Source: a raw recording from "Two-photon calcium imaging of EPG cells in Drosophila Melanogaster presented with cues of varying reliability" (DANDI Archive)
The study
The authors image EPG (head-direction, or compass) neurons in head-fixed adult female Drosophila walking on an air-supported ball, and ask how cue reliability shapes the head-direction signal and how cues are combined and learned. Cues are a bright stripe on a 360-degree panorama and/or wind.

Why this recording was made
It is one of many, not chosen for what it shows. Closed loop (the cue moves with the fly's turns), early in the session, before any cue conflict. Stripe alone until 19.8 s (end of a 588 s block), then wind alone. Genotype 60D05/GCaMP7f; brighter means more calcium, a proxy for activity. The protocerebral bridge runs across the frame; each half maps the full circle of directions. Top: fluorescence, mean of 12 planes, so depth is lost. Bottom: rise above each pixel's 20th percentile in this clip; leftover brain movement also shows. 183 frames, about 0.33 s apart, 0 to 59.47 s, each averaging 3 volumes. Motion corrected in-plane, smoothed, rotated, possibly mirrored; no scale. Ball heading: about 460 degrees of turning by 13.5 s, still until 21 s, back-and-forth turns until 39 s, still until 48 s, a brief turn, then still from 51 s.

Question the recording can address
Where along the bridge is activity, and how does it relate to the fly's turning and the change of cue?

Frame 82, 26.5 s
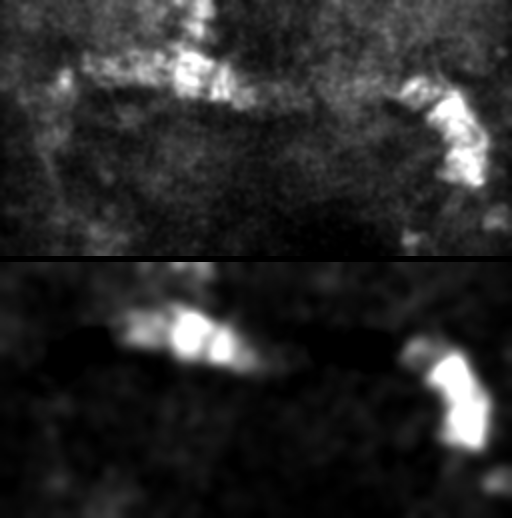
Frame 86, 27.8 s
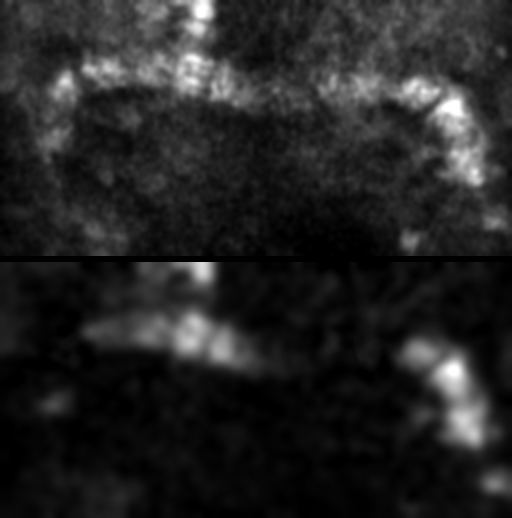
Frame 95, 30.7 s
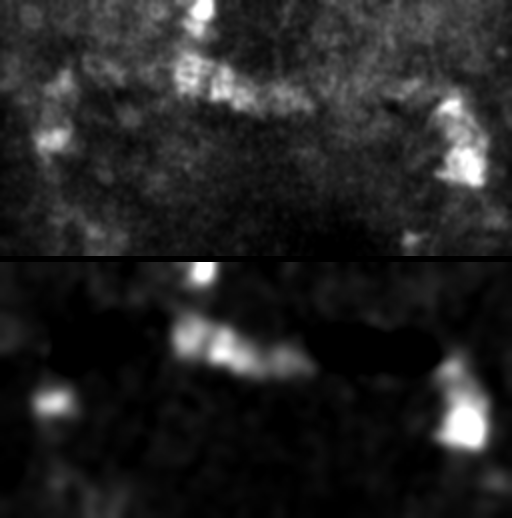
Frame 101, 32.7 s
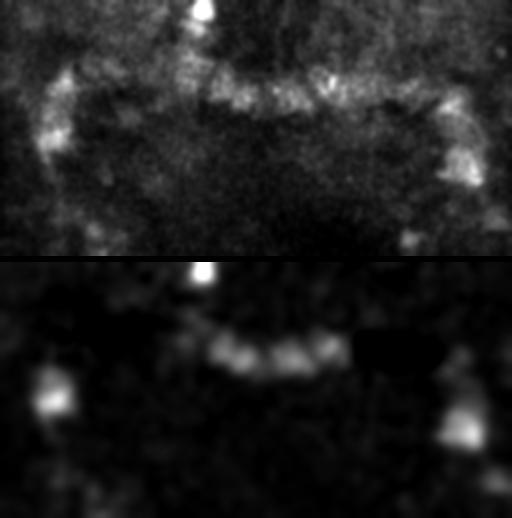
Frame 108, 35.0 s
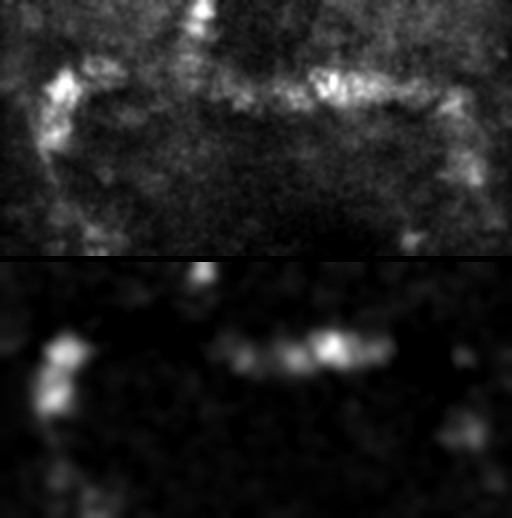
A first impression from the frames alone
Compass moves steadily against the fly's turn under wind alone. Seen: from about 30 to 36 s activity passes continuously through neighbouring glomeruli in both halves, about 150° in the reversed direction. The ball record shows a net turn of about 55° the other way. A shift of both halves over several seconds is not calcium lag. Established: PEN turning input should move the bump with the turn. Inference: wind pulling the bump to a new offset, drift without the stripe, or poor integration of this turn direction could each cause it. The background does not say which.

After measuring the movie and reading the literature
Fly compass slides against one turn under wind
Soon after a visual landmark was replaced by wind, one fly's internal compass slid for about four seconds in the opposite direction to the fly's own turning; whether it was slipping loose or being pulled to a new setting by the wind cannot be decided from this recording.

EPG neurons hold an estimate of heading, seen in the bridge as two matching bumps. The cause of the event could not be tested here: nozzle angle, full-rate heading and a no-cue block are missing.

What is seen is solid in one fly. From 30 to 36 s the bump moves about -130 deg across the wrap, alike in both halves, while the ball turns +55 deg net. The first 1.5 s is not opposed. From 31.5 to 36 s the ball turns +80 deg and the bump moves -62 to -94 deg. The same measurement follows a turn just before it (ball -119, bump -123 to -156). Zero lag fits best; a 1.5 s delay would shrink the mismatch but fits worse. In-plane motion, arc choice and the bright branch do not produce it. Plane averaging is unlikely to move both halves together, but planes could not be separated.

It repeats weakly. One of 5 other flies qualifies (fly 55). Over six flies, opposed windows number 2 of 37 under wind and 0 of 53 under stripe with both phase methods, but 1 of 53 under stripe with one method. This does not show that wind is special. Offset slips of 100 deg or more in 4.5 s occur in 5 of 6 flies, under either cue.

I prefer slipping of a compass not yet anchored by the new cue. The offset slides from about +40 to -200 deg through the wind period, consistency while moving falls from 0.70 to 0.09, and the bump differs by 150-200 deg at a revisited heading. Three results count against a simple version. Consistency is lower under wind in 5 of 6 flies, but equally lower under the second cue in 5 of 6. The slide is too directed for shuffled offset steps and much larger than a published model's diffusion (my inference). And after 36 s the offset stays between -147 and -225 deg, as an anchor would give.

That anchor, a pull by wind, has a nominal fit (p 0.02) in this fly only. It disappears when 30-36 s is left out (p 0.90) or the other phase method is used (p 0.38). Direction-biased turning input and a ball-tracking fault are less likely but open.

The source paper reports drift with air off, individual accuracy differences, and slow improvement after a cue appears; movement against rotation is described for inverted gain. The nearest paper outside it, PMC5440168, reports drift and larger slow shifts in darkness. What remains new is one clean example of a slide against a turn under closed-loop wind: a case of known bump-heading slippage, cause unresolved.

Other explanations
1. Wind pulls the bump to a new offset (about 28%). For: steady one-way slide, then offset -147 to -225 to the end. A fit of offset velocity on offset gives R2 0.35, p 0.02 against rebuilt random walks, stable point -187 deg. Against: p is uncorrected and only 1 of 6 flies (others 0.27-0.75); with PCA phase p = 0.38; leaving out 30-36 s, p = 0.90, so the fit rests on the event itself. Most of the later plateau is the fly standing still.
2. Direction-biased integration of self-motion (about 9%). For: under wind positive turns sum to +147 ball, -11 bump; negative -303, -288; the same lean in flies 54, 55 and 60. Against: under stripe positive turns are followed (+462, +525); fly 61 is symmetric; the event dominates the sum; undercounting alone does not reverse the bump.
3. Ball-tracking or nozzle fault (about 6%). The paper says the camera was placed to avoid nozzle occlusion. Neighbouring turns agree, but raw ball video was not available.
4. Calcium or clock lag (about 1%). Zero lag fits best.
5. Brain movement or projection (about 1%). Checks.

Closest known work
Nearest: PMC5440168, Turner-Evans 2017 (opened passages). EPG bump tracks heading in darkness "albeit with some drift", with "larger, low frequency shifts" between bump and heading. Same: bump and heading slide apart in walking flies. Differs: darkness, and no counter-turn slide is described in the passages read.
PMC12321575 (opened passages): the same dataset; drift with air off, individual accuracy differences. Differs: counter-rotation only for an inverted stripe.
PMC9286743, Vafidis 2022 model (opened passages): integration error in darkness spreads like diffusion, D = 24.5 deg2/s. By my inference that gives only about 10-15 deg SD in 4.5 s, far below the 164 deg offset slip, which counts against pure random drift.
PMC10060160 (search abstract only): mouse head-direction cells drift without referents.
Left as new: one well-measured slide against a turn under closed-loop wind, plus one weaker case. Seelig & Jayaraman 2015 could not be opened; Okubo et al. 2020 was not found.

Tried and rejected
- Separate halves, PCA phase, four baselines, 100 jittered arcs, edge-shifted arcs, masked branch: the counter-shift survives all.
- Lags of -3 to +3 s: none makes the bump follow the turn.
- Collapse or splitting of the bump: width and amplitude normal. The stripe-block offset jump at 0-4.5 s is as large (up to +155 deg in 4.5 s) but not opposed, and includes a broad, weak bump.
- Bump as a fixed function of heading throughout wind: contradicted by revisited headings, though a settled map after 36 s is not excluded.
- Wind-pull fit: depends on the event.
- Random pairing of offset steps with turns: too rarely gives the event in this fly; in flies 54 and 55 opposed windows arise in 5-20% of shuffles.
- Consistent direction bias: not in every fly.

